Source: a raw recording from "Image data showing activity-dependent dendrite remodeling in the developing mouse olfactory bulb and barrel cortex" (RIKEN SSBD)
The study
Two-photon calcium imaging of the mouse olfactory bulb in the first postnatal week, when mitral cells prune their primary dendrites to a single glomerulus. The collection includes recordings without stimulus and amyl acetate trials in control and OSN-TeNT pups, whose olfactory sensory neurons express tetanus toxin light chain, a blocker of transmitter release.

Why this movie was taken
It is one of several odour trials at P6 in OSN-TeNT pups, recorded in vivo. GCaMP6f is in mitral/tufted cells (dendrites; glomerular layer inferred, not labelled). Left: fluorescence in grey. Right: dF/F of the same field, black (0 or less) through purple and orange to pale yellow (0.3 or more), against a running 120 s median that can hide slow changes. One plane, 509 x 509 µm, 1.99 µm per pixel; 531 frames, 1.128 s apart, each the mean of 2 scans, covering 0 to 599 s. A file check counts only about 266 distinct frames, so some may be repeats. Amyl acetate was given for some tens of seconds at unknown times; its dilution is recorded inconsistently, and whether the pup was awake is unrecorded. Motion, focus drift and bleaching are uncorrected; fine speckle is noise. Dendrite remodeling cannot be seen on this timescale.

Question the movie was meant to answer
What calcium activity, if any, occurs in mitral/tufted cells of an OSN-TeNT pup during an odour trial, and where and when?

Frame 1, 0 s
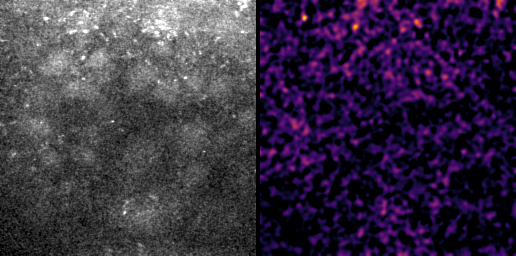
The mitral and tufted cells of this P6 olfactory bulb appear to be near rest, with no glomerulus clearly active. Their GCaMP6f fluorescence forms hazy, rounded patches roughly 40-70 µm across, probably the dendritic tufts of many cells gathered in separate glomeruli. dF/F is raised a little over most of the field, but it lies over tufts and gaps alike and fills no single patch. Higher values near the top edge and in one patch at the left are too scattered to call calcium entry; a baseline offset or tissue movement could produce them.

Normally, sensory axons carrying the same odorant receptor converge on a glomerulus and release glutamate onto these tufts, and the resulting depolarization admits calcium that GCaMP6f reports. In this pup, tetanus toxin light chain should cleave VAMP2 in the sensory terminals, so odour may excite the sensory neurons yet fail to drive their targets. In other work, neonatal mitral/tufted cells also generate activity inside the bulb through glutamate passed among their own dendrites: travelling waves at P1-2, but a glomerulus-by-glomerulus patchwork from about P3, and this activity is needed for dendrite pruning [PMC11873734]. The trial therefore asks whether amyl acetate still recruits particular glomeruli, or whether any activity is internally generated. Both could look like single glomeruli switching on at this age, so with odour timing unknown they will be hard to tell apart.

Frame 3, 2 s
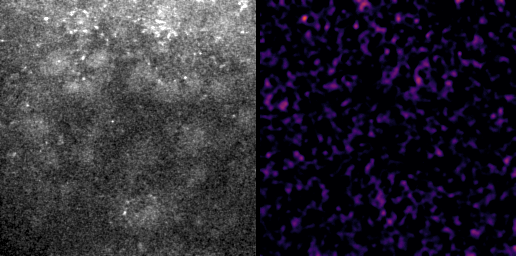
The mitral and tufted cells stay quiet, and no glomerulus switches on during these 2 s. Fluorescence sinks by about 7% across nearly the whole field, by much the same fraction in upper and lower tissue and in the gaps between glomeruli as within them, and the slightly raised patch at the left fades with the rest. A response carried by particular sensory inputs should instead fill individual tufts and leave neighbours dark.

The broad decline could in principle be the tail of a bulb-wide calcium event that began before recording. That is unlikely at P6, when internally generated activity in other work is a patchwork of single glomeruli rather than a wave [PMC11873734]. An effect of starting the scan, such as fast early bleaching, is likelier, because the drop ignores glomerular borders and other trials of this pup also begin with a smaller fall. Either way, this quiet says nothing yet about the toxin's block, as odour may not have been delivered.

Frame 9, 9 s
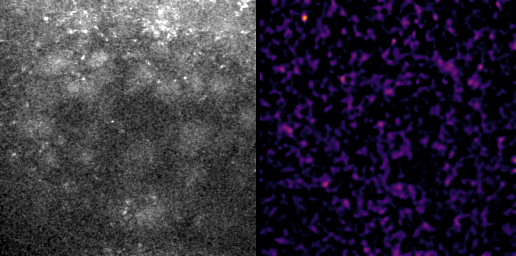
The mitral and tufted cells remain quiet to 9 s. No glomerular tuft fills with signal, and the dF/F speckle rearranges from frame to frame without outlining the rounded patches. A slight, diffuse increase in the last second or two crosses glomerular borders and is no larger than earlier fluctuations, so it is not evidence of a network event.

The one persistent feature is a spot about 10 µm across near the top edge. It was already raised when recording began, dips to about 0.18 at 2-3 s and climbs to the top of the dF/F range at 7 s, staying high to 9 s. It sits on a punctum already bright in the raw fluorescence, whose brightness hardly changes. Sustained calcium in a small dendritic segment or cell body is possible, but a single brief GCaMP6f transient should decay within this time. More probably, a slight movement or the start-up brightness change shifts a compact bright object against its baseline.

The earlier decline did not continue, so it was a brief start-up change rather than steady bleaching. The quiet still cannot test the toxin's block, because odour timing is unknown.

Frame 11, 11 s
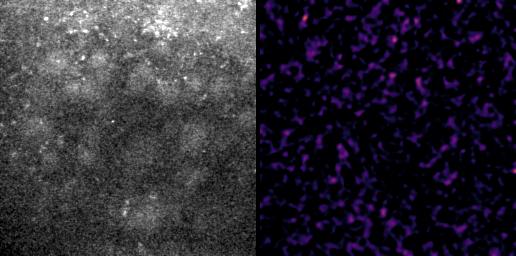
The mitral and tufted cells stay quiet through 11 s, with no glomerular tuft filling with calcium signal. The slight diffuse rise at 9 s has subsided, and the raised dF/F clusters at 9 s and 10 s do not persist in the same places. One dim cluster at 11 s approaches glomerular size, but it lies near the edge of a tuft rather than filling it and appears in a single frame, so it is within the noise.

The small spot near the top edge weakens at 10 s and is still faintly raised at 11 s, having been elevated with one dip since the recording began. A single GCaMP6f transient would probably have faded sooner, so a compact bright object shifting slightly against its baseline still fits better than dendritic calcium entry, although repeated local firing is not excluded. These tufts show neither odour-like recruitment nor a synchronized network event so far.

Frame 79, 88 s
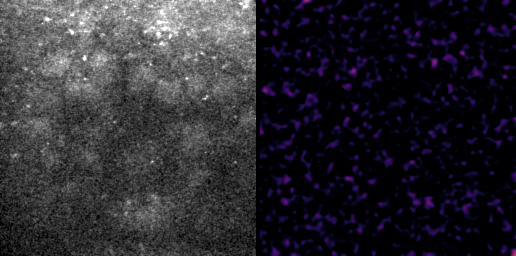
The mitral and tufted cells stay near rest through 88 s. No glomerular tuft fills with calcium signal at any moment of this interval, and no rise in the raw fluorescence suggests a slow tonic response hidden by the running baseline. A rise of about 5% lasting ten seconds in one tuft would stand out, so a sustained odour response is unlikely; a flicker of a second or so below about 10% could still be missed.

Three compact flashes do occur, at about 41, 70 and 85 s, the first two near the top of the dF/F range. Each is only a few micrometres across, appears in a single frame of about 1 s, and leaves nothing in the frames on either side. A very brief event in a fine dendrite is conceivable, but isolated detector noise or a passing particle fits better, as no tuft responds with them and they lie far apart.

Diffuse dF/F is slightly higher at 76 s and lower at 88 s, in and between glomeruli alike, which is not the pattern of network firing. Several compact puncta shift slightly as the tissue creeps sideways. The early spot near the top edge does not recur, giving no support for repeated local firing.

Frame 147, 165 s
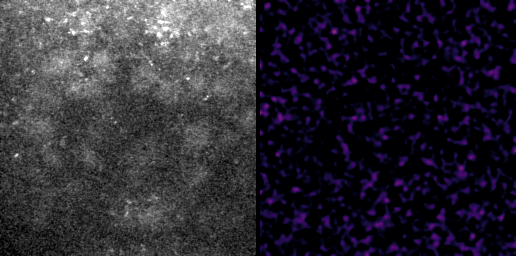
A group of mitral/tufted dendrites, or the tissue above them, produces the first lasting signal of the trial. From about 136 s fluorescence climbs in an oblique zone that begins at the upper border of the large lower glomerulus, crosses the dark gap and reaches the faint central glomerulus by about 147-150 s. The zone is roughly 150 µm long and 50-80 µm wide. It peaks 12-15% above baseline at 150-157 s, more than three times the largest fluctuation elsewhere, and falls back within 2-3 s, so it has gone by 160 s.

Sustained firing that builds up and then stops could do this, whether internally generated or driven by residual odour input; in anaesthetized adult rats mitral cells fire in bursts lasting over 100 s [PMC4254087]. Against a single glomerular response, the zone follows neither tuft's outline and the dark gap brightens by about the same fraction as the tufts. A vessel narrowing above the focal plane could lift its shadow in that way, as seen with calcium-insensitive GFP in cortex [PMC12119086]. Focus drift is unlikely, because the surroundings do not change with it.

Neither cause can be read from these frames. A streak at 101 s lacks a tuft's outline and does not persist. The event does not test the toxin's block without the odour time.

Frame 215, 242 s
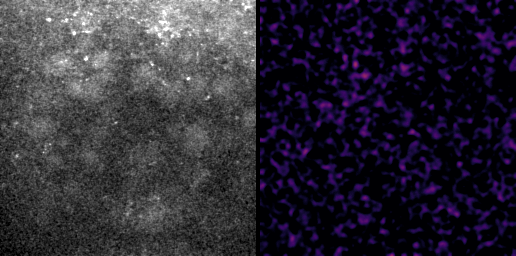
The mitral and tufted cells show no clear glomerular response through 242 s. The oblique zone between the central and large lower glomeruli, which had brightened before 158 s, stays at its baseline, so whatever raised it does not return in this interval.

At 229 s one loose dF/F cluster spans the upper-left tufts and the dark gap toward their central neighbour, and another lies among the faint tufts at the left. Weak calcium entry shared by neighbouring tufts could produce this, as in a small internally generated event or residual odour drive. Against that, the signal crosses glomerular borders, no tuft clearly brightens in the raw fluorescence, and the rise, about 2% when averaged over 232-243 s, is no larger than fluctuations at other times. Noise or slight movement is likelier.

Diffuse dF/F moves up and down by about 1% in tufts and gaps alike, so the higher values from 216 s are not network firing. Compact puncta at the left change brightness as the tissue continues to creep sideways. The toxin's block remains untested.

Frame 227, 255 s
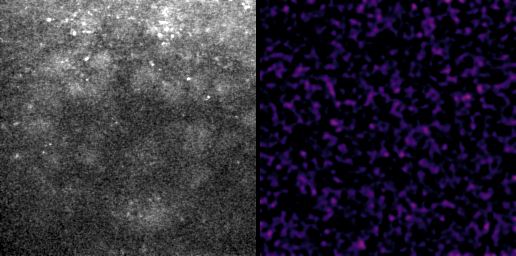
The mitral and tufted cells remain quiet from 242 to 255 s, with no glomerular tuft filling with calcium signal. At moments about 2 s apart, the raised dF/F spots change position each time and do not outline the rounded patches. Overall dF/F is slightly higher at 246, 251 and 255 s than at the moments between, in tufts and gaps alike. These peaks belong to a regular cycle of about 4.5 s that runs through the trial, adds the same small amount of light to bright and dim tissue, and has the same period in other trials of this pup. It is therefore probably instrumental rather than repeated network firing.

The loose cluster seen over the upper-left tufts at 229 s does not build again, which weakens the case for sustained or recurring activity there. A single brief event remains possible. The right-hand tuft looks slightly fainter by 255 s and some compact puncta at the left dim, without a matching dF/F pattern, so a small focus shift is likelier than falling calcium.

This closer sampling makes a response lasting several seconds unlikely here, but without the odour timing it cannot show that the toxin silenced sensory input.

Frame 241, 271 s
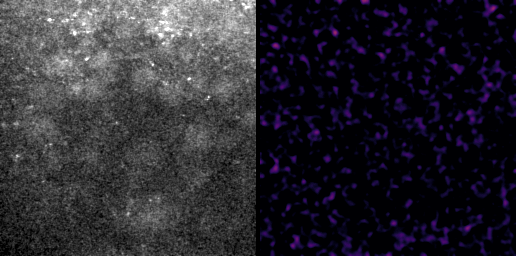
The mitral and tufted cells stay quiet as glomerular populations from 255 to 271 s, but one tiny site among the upper-left tufts flashes. At 269 s a spot roughly 10-15 µm across comes near the top of the dF/F range, and the raw fluorescence there about doubles. The flash fills a single frame of about 1 s and is absent from the frames just before and after.

A brief calcium transient in one dendritic segment or small cell body could fit inside one frame. A compact bright object passing through focus fits equally well, especially as a weaker spot appears at the same moment about 40 µm away, close to another bright punctum. The surrounding tuft does not fill with signal, so neither odour recruitment of a glomerulus nor a synchronized network event is supported.

A loose cluster farther left at 258 s fades by 261 s, and diffuse dF/F is low again at 271 s. Repeated transients at exactly the same spot would favour dendritic activity.

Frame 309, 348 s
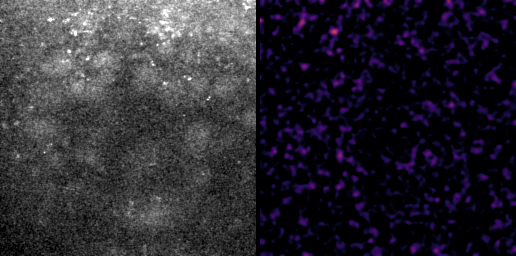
The mitral and tufted cells still show no glomerular response through 348 s: no tuft fills with signal or clearly brightens in the raw fluorescence, and the oblique zone between the central and large lower glomeruli stays at its baseline. A response sustained for tens of seconds would have been caught, but weak events of a second or so could be missed.

The clearest local signal is a spot roughly 10-15 µm across at 348 s, on a compact bright punctum above the upper-left tufts. It reaches only about half the dF/F range, for one frame, and earlier values there at 271 and 284 s do not exceed the speckle. Calcium entry into one dendritic segment or cell body could do this. Neighbouring puncta also appear, fade or shift as the tissue slowly creeps, so movement carrying the punctum against its baseline is likelier.

At 322 s dF/F is higher over much of the lower field, including the left edge of the large lower glomerulus, but it crosses gaps and has subsided by 336 s. This matches a crest of the 4.5 s brightness cycle, which shows most where tissue is dim, and need not reflect firing. The toxin's block remains untested.

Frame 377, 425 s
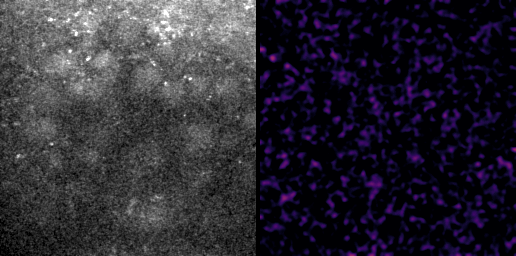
The mitral and tufted cells still recruit no glomerulus between 348 and 425 s, and the local signals are isolated one-frame flashes. At about 349 s, in the dim tissue beside the large lower glomerulus, and at 399 s, about 100 µm to the side of that glomerulus, a compact spot reaches the top of the dF/F range; each is only a few micrometres across. At about 420 s a weaker, broader spot appears among the upper-left tufts, roughly 15 µm from the one at 269 s. None has a punctum beneath it in the frames immediately before or after.

A brief calcium transient in a small cell body or dendritic segment could produce the 420 s spot. The 349 and 399 s flashes are too small and sharp for a cell body, rise from almost dark tissue and leave no trace, so detector noise or a passing particle is likelier than firing.

The spot above the upper-left tufts is at most weakly raised at 361 s and gone by 374 s, so it gains no support as a firing site. One loose cluster at 399 s lies largely in a dark gap between tufts, and diffuse dF/F rises and falls in tufts and gaps alike, which does not suggest network firing.

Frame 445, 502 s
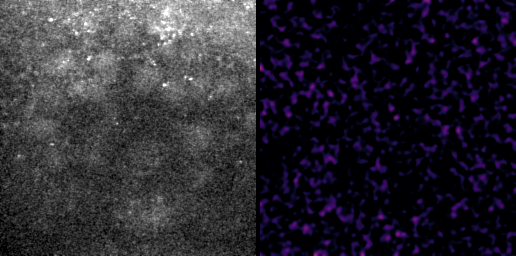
The oblique zone between the central and large lower glomeruli brightens a second time, so the mitral/tufted dendrites there, or the tissue over them, are doing something that recurs. Fluorescence climbs from about 425 s, holds 10-12% above baseline from about 440 to 490 s, and is back by about 502 s. It occupies the middle of the zone that brightened at 136-158 s, with little rise at its far end over the central glomerulus.

Recurrence in one place for tens of seconds rules out speckle and argues against a chance focus shift. A prolonged burst in a few dendrites would fit, whether driven by odour or generated within the bulb. So would a vessel above the plane narrowing and lifting its shadow, since the signal again includes the gap and follows no tuft. Meanwhile a strip through the farthest upper-left tufts dims by 2-4% at about 470-495 s and recovers, which local shading could also explain.

A punctum about 10 µm across, just below the left-hand tuft, is bright from about 465 to 490 s, nearing the top of the dF/F range at 476 s. A neighbour roughly 20 µm away barely changes, so a simple swap of objects through focus is not shown; sustained calcium or slow movement remains possible. The toxin's block remains untested.

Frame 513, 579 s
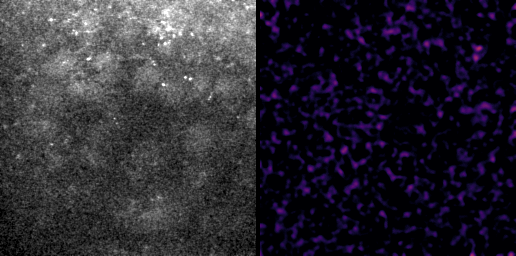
The mitral and tufted cells recruit no glomerulus from 502 to 579 s, and the oblique zone between the central and large lower glomeruli stays close to its baseline after its second episode. The farthest upper-left tuft dims by about 5% at roughly 555-575 s and has recovered by about 580 s, while its near neighbour does not change. That is too local for a focus change of the whole field; fainter tonic calcium, or shading from a vessel above it, could explain it.

The clearest local candidate is a pair of spots, each roughly 10 µm across, above the right-hand tufts at 579 s. It stays well below the spots at 269, 399 and 476 s, was absent at 566 s, and has no distinct punctum beneath it. Weak firing in a fine dendrite is possible, but noise or movement is likelier. A short streak below those tufts at the same moment lacks a glomerular outline.

Of the earlier sites only the oblique zone has recurred. The absence of a response filling any one tuft is consistent with blocked sensory transmission, but without odour timing or a control it cannot demonstrate it.

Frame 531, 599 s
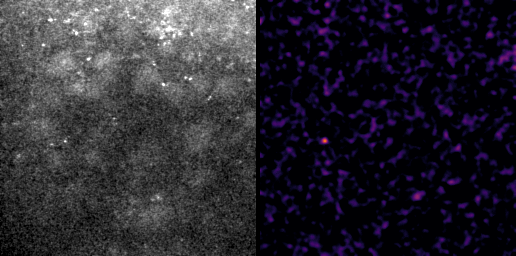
The mitral and tufted cells end the trial without recruiting a glomerulus: from 579 to 599 s no tuft fills with signal, and the oblique zone between the central and large lower glomeruli shows no third episode. The clearest change is local. A punctum below and beside the left-hand tuft is weakly raised in dF/F from about 587 s and reaches about two-thirds of the range at 599 s, as it brightens in the raw fluorescence.

It lies about 45 µm from the punctum that was bright at 476 s, so it is a different object and not a repeat at the same site. Firing in a dendritic segment or small cell body is possible. However, a climb over more than 10 s, while a neighbour about 25 µm away fades slightly, fits gradual tissue movement better than a single GCaMP6f transient. A weaker spot at 599 s likewise sits on a punctum at the large lower glomerulus's upper edge. The pair seen at 579 s is gone by 582 s.

This closing stretch thus shows only ambiguous local signals and no response confined to one glomerulus. That is compatible with the toxin's block, but does not prove it.

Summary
Mitral and tufted cells gather their dendritic tufts in glomeruli, where sensory axons normally release glutamate. The resulting depolarization admits calcium, which GCaMP6f reports. In this pup, tetanus toxin should block that release. In other work, bulb-generated activity persists without sensory input, as waves at P1-2 and as a patchwork of single glomeruli from P3 [PMC11873734].

The tufts stayed as rounded patches and none filled with signal. A 7% fall in the first seconds ignored glomerular borders and is probably a start-up effect.

One place did change. An oblique zone, about 150 µm long, between the faint central and the large lower glomerulus brightened by 12-15% at 136-158 s, rising slowly and ending within about 3 s. Its middle part brightened by 10-12% at about 440-490 s. The zone crosses two glomeruli and the gap between them. Sustained calcium in dendrites could do this; so could a narrowing vessel above the plane, which changes two-photon signals in cortex even with calcium-insensitive GFP [PMC12119086].

Flashes at 41, 70, 85, 269, 349, 399 and 420 s each filled a single frame. Two puncta near the left-hand tuft brightened for longer, one around 465-490 s and another at 587-599 s, while the tissue crept about 10 µm sideways over the trial.

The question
The movie answers the question partly. Activity may have occurred in one oblique zone at 136-158 s and about 425-500 s, but its cause cannot be settled here. A similar episode of about 33 s, in about the same place, appears in one other trial of this pup and not in a third. No glomerulus was recruited on its own and no bulb-wide event occurred; across all frames, a 5% rise lasting ten seconds in one tuft would have stood out, while second-long signals below about 10% could be missed.

The episodes last as long as an odour pulse might, but without the odour times they cannot be assigned to it. Nor, without a control trial or proof that these cells could respond, can the quiet elsewhere be credited to the toxin.

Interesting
1. The same oblique zone brightens twice here and once in another trial. It may be a group of dendrites firing for tens of seconds, or the shadow of a vessel. I am confident it is real and undecided on the cause. Imaging a calcium-insensitive red marker or dye-filled vessels together with GCaMP would separate them.

2. The tufts stay in discrete patches throughout. Glomerular grouping of dendrites may therefore survive sensory silencing to P6. I am fairly confident of the patches, less so that they are glomeruli; this movie cannot show whether single cells have pruned. Labelling sensory axons and tracing sparse mitral cells in control and OSN-TeNT pups would test this.

3. The patchwork activity reported from P3 is not evident: no single tuft lights up in 10 minutes. It may be infrequent, too weak for this noise level, or suppressed by brain state. Confidence is low. Odour-free recordings with known wakefulness, in control and OSN-TeNT pups, would test this.

